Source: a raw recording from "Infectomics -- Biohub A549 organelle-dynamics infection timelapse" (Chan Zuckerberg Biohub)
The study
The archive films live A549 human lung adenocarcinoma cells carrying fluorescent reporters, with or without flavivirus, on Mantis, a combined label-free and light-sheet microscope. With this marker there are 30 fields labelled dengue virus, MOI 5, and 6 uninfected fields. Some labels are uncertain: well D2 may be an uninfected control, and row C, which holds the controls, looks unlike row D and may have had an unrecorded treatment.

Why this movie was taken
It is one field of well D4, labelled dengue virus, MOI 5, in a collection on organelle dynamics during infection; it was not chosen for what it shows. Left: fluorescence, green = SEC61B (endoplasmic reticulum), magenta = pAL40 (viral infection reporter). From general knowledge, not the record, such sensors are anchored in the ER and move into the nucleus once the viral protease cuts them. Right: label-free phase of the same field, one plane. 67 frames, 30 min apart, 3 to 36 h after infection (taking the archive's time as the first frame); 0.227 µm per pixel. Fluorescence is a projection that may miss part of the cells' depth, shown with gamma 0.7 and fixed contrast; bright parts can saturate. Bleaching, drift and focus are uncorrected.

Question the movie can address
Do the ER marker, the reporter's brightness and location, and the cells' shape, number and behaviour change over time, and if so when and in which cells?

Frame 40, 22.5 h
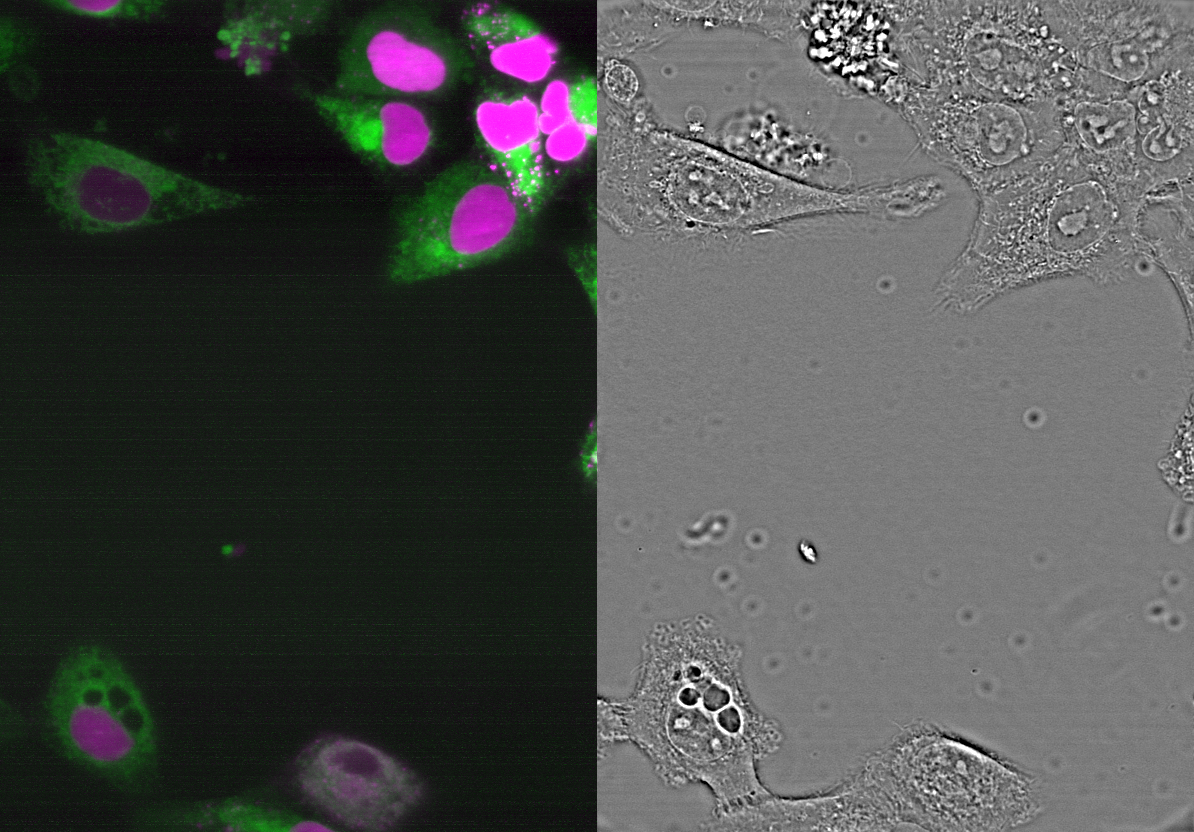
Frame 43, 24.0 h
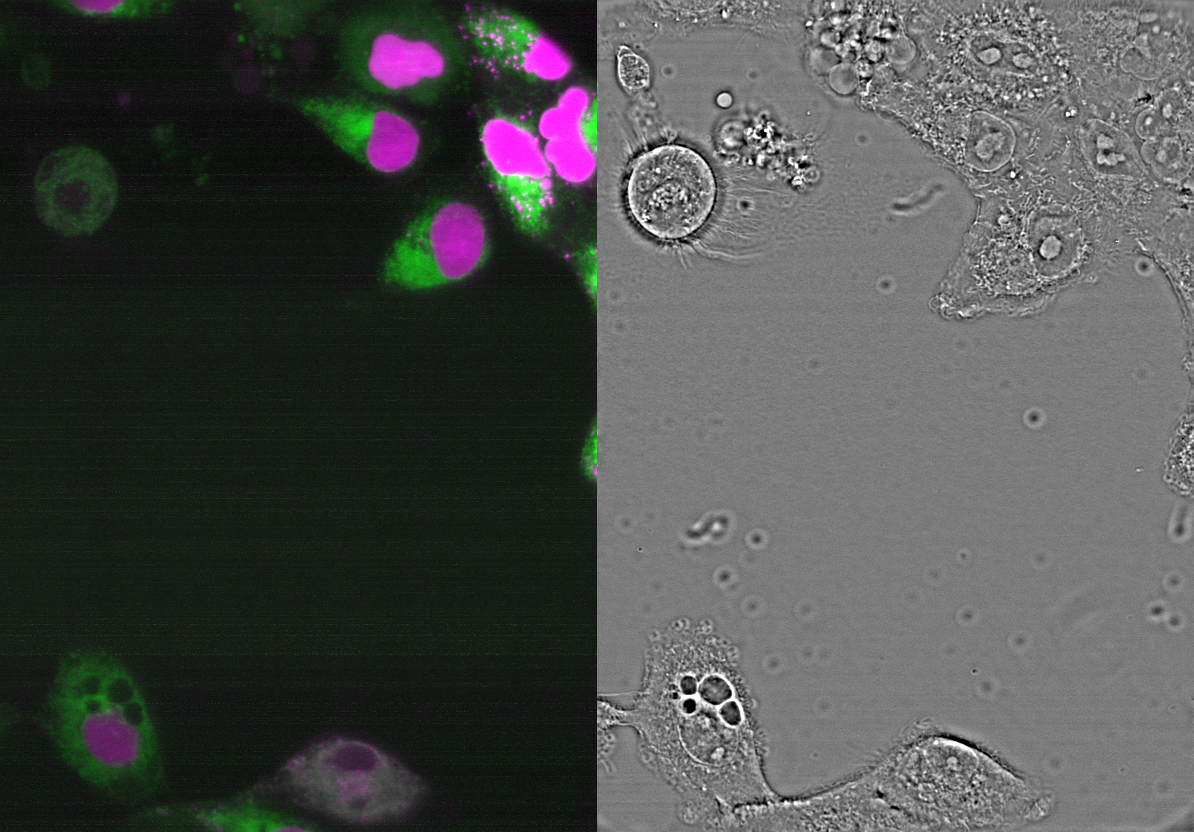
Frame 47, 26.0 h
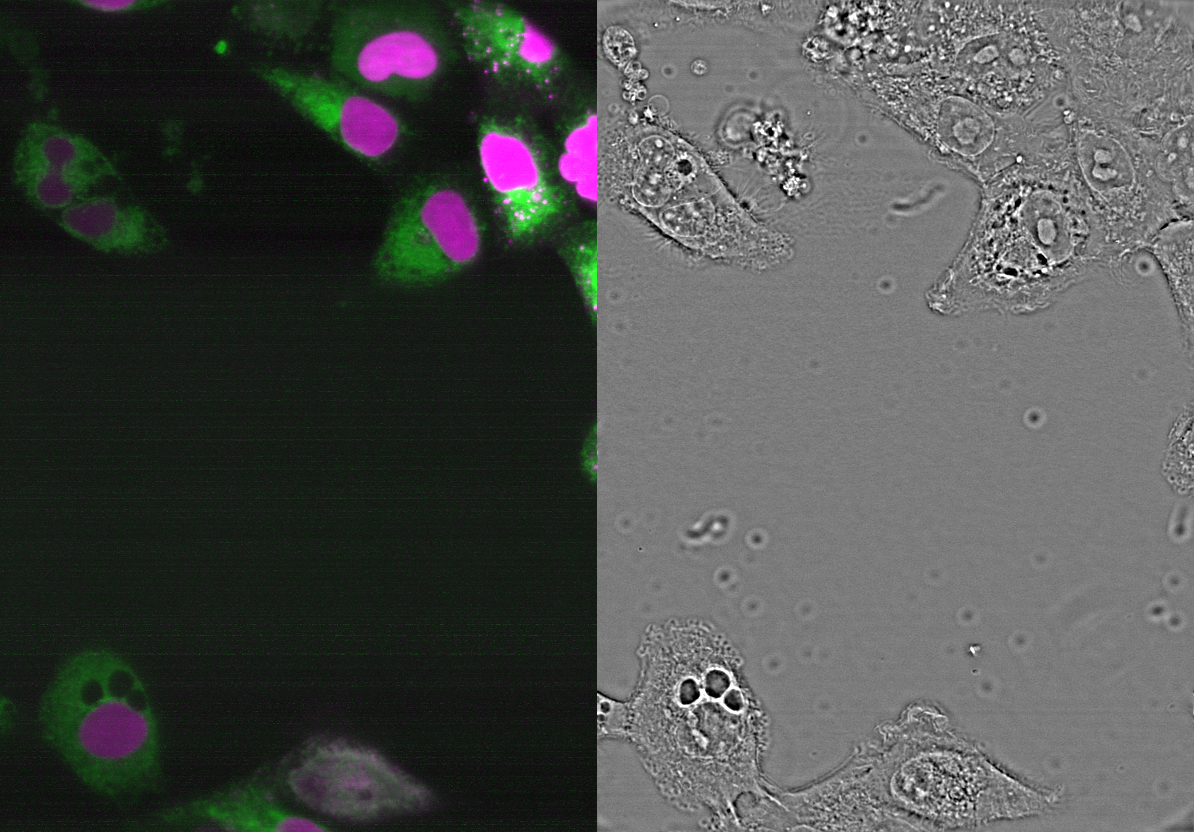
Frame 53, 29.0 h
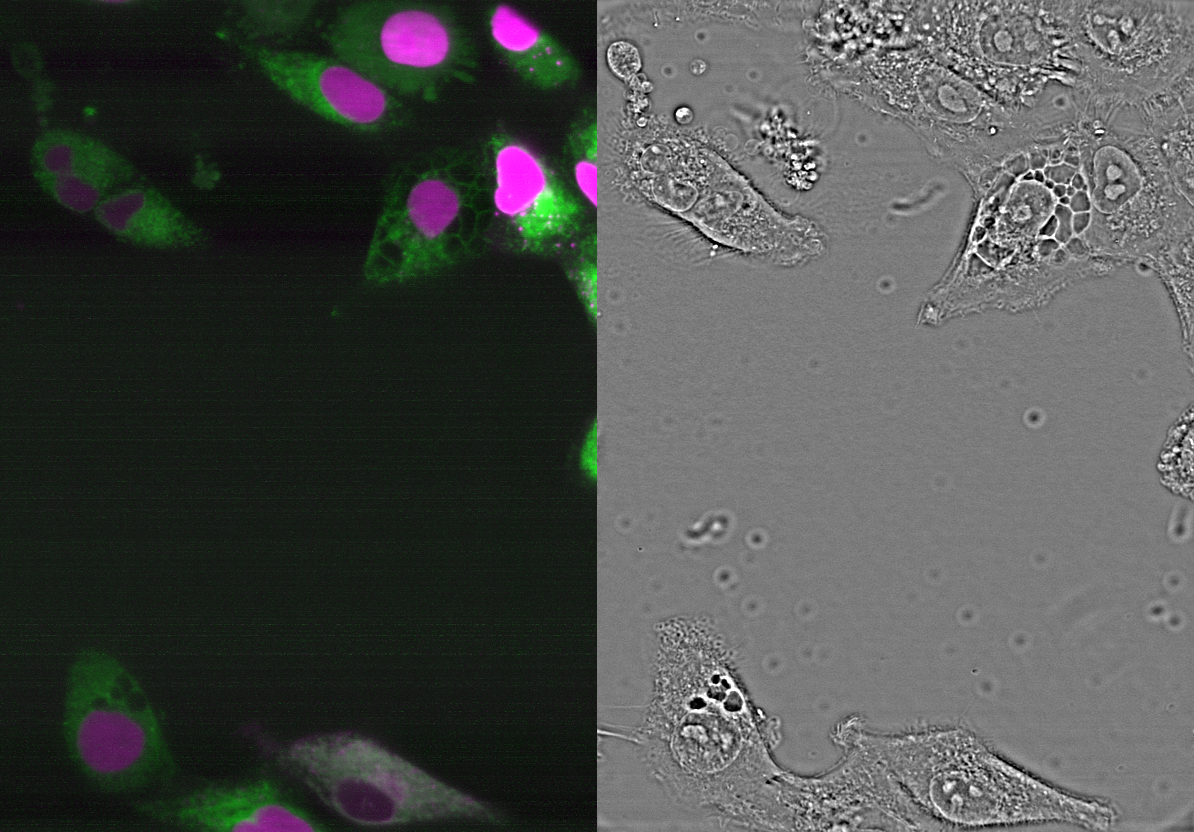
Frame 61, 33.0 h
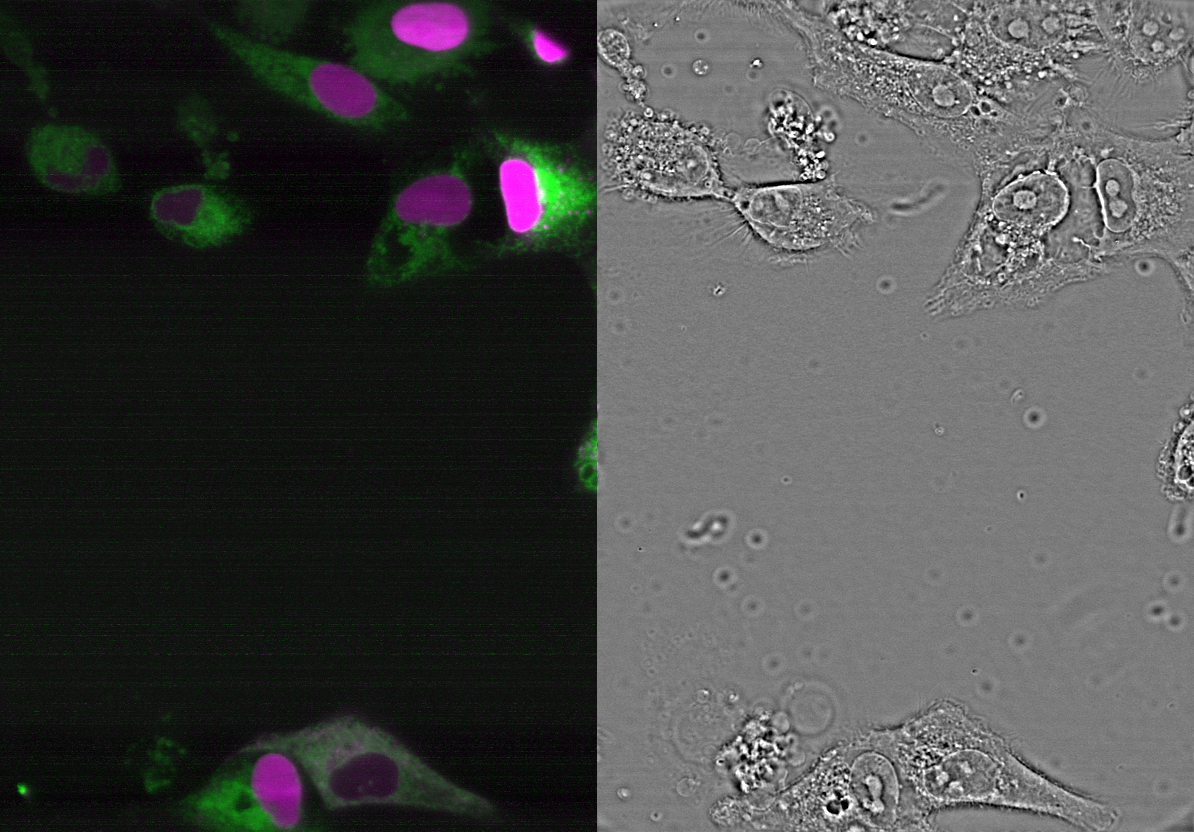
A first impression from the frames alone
Vacuolation starts beside the nucleus, fills an activated cell as a foam within hours, then coarsens into a few large spaces while its sister is spared. Frames: small SEC61B-free holes lie against the nucleus at 25.5-26 h, where the compact ER had sat. Holes reach the cell margin by 26.5-27.5 h, form a polygonal honeycomb with thin SEC61B-containing walls by 29-30 h, and merge into large clear spaces by 32 h. The cell stays attached and keeps nuclear pAL40, and its sister does not do this. The contents look clear in phase, unlike the dark, bright-rimmed vacuoles of the lower-left cell. Knowledge: paraptosis-like ER dilation, methuosis-like macropinosome fusion and failed endolysosome fission (PIKfyve loss) can all produce merging vacuoles. Inference: a juxtanuclear start and SEC61B in the walls make ER dilation worth testing, but ER squeezed between other compartments would look the same. The split between sisters suggests a threshold rather than a uniform effect of infection.

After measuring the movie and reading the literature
Some infected cells fill with watery foam
In two wells of dengue-exposed human lung cells, about six or seven cells filled with clear bubbles, quickly in the one cell measured, and in two of them the foam was gone again some six hours later with the cells still attached.

What is missing comes first. No movie here is a matched uninfected control, no marker identifies the swelling compartment, and the automatic census failed, giving control fields scores like infected ones. Cause and mechanism are therefore untested.

What is seen: in D4, the lower daughter of a division at about 12.5-13 h, with nuclear pAL40, looks ordinary until 25.5 h. At 26.0 h vacuoles are scattered through its perinuclear cytoplasm; by 29-30 h they form a honeycomb with thin SEC61B partitions, and from 31.5 h a few large spaces. Phase texture jumps from 38.5 to 53.7 in one frame; the hole count peaks at 32 and falls to about 10, while the largest grows from about 6 to nearly 40 um2. The nucleus's projected area dips from 149 to about 105 um2 and returns, though an earlier drop from 188 to 155 preceded the foam.

The juxtanuclear start fails its test: the first vacuoles are no nearer the nucleus than cytoplasm in general (0.61 vs 0.64). The sister does not foam but later shows a few small vacuoles; one pair cannot show a threshold, and the much brighter neighbour does not foam.

By eye, about 5-6 D3 cells make the same honeycomb. Honeycomb thus occurs in 2 of 2 fields with widespread nuclear pAL40 and 0 of 4 without, a link with infection resting on two wells. One D3 foam cell has only weak nuclear signal. In one adjacent D3 pair, foam starts at the facing margins at 26.5-27 h and is gone by 33-33.5 h with both cells attached: 2 of about 6-7 cells, one event.

Could the imaging make this? Phase is one plane, so vacuoles could leave focus; fluorescence is a projection that may miss depth and can overlay stacked cells. The D4 foam appears in both channels and evolves over hours, so projection is an unlikely source. The D3 disappearance is also seen in both channels, but flattening or movement out of the recorded depth is not fully excluded. Bleaching or shut-off can explain the SEC61B and pAL40 decline, which began before the foam.

Clear fusing interiors suggest fluid, by inference. SEC61B walls fit dilated ER and equally ER squeezed between swollen endosomes; persisting ER, marginal onset and disappearance tilt me only slightly to the latter. The nearest work opened is PMC6971992, on lethal ER-derived vacuolation with Zika; dengue exposure vacuolates monocytes. What remains as possibly new is the live course in dengue-exposed A549 cells and its clearance in two.

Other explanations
1) Paraptosis-like ER dilation (about 0.4). For: ER-derived vacuoles reported for Zika (PMC6971992); SEC61B in the walls; ER mass and signal shrink. Against: foam disappears in two D3 cells; the D4 cell remains attached 10 h after onset; part of the ER stays reticular. A membrane marker cannot separate dilated ER from ER squeezed between other vacuoles; a luminal ER marker, LAMP1 and fluid-phase dye are needed and absent.
2) Lipid droplets (<0.05): interiors are dark to neutral, polygonal and fuse.
3) Light, density, medium ageing or reporter overexpression rather than virus (about 0.25 as cause). Against: no honeycomb in four movies with the same imaging. For: no matched control.
4) Artefact of focus, projection or display (<0.03 for the D4 foam; see full report for the recovery claim).
5) Threshold difference between sisters: one pair, with a few vacuoles in the sister, so not testable; adjacent D3 cells foam together (relationship not traced).

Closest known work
Nearest opened: PMC6971992 (passages read), a review citing Monel et al. 2017 for time-lapse and EM of ER-derived vacuoles and paraptosis-like death in Zika-infected cells. Same: massive vacuolation in flavivirus infection. Differs: Zika, lethal. Monel itself could not be opened, so whether it tested dengue or saw recovery is unchecked.
PMC7508361 (passages read): Zika in human myoblasts, strong vacuolation by EM at 48 h, read as paraptosis. Differs: Zika, fixed cells.
PMC8121593 (passages read): dengue exposure vacuolates blood monocytes, 82.5% vs 24.1%, tied to TNF-alpha. Differs: leukocytes, fixed smears, no ER marker.
PMC9640912 (passages read): ER-anchored, protease-released nuclear reporter plus ER marker, live dengue infection. Same kind of tool; foam not seen in the passages returned, full text not read.
PMC11581322 (abstract only): transient vacuolation by BK polyomavirus; different virus and timing.
PMC9267113 (abstract only): drug-induced vacuolation in A549, so the line can do this without virus.
Left as possibly new: the live course in dengue-exposed A549 cells, with disappearance in two cells.

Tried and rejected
Automatic honeycomb detector on all six movies: failed. It ranked granular, edge and dead cells above the known foam cells and gave D2 (peak 11.9) and C4 (11.4) values like D3's (12.3) and above D4's (9.2); it neither supports nor refutes absence in the controls. First segmentation crashed, rewritten. The radial test can reject only a strong juxtanuclear bias: baseline texture already gives 28-35 dark spots per frame, and the cell edge is ER-defined. The ER mask is cut near the bright neighbour after about 28 h, so late hole counts and areas are lower bounds. Nuclear compression in D3 was not measured. Not possible here: compartment markers, matched uninfected row-D field, phase z-stack, long follow-up.

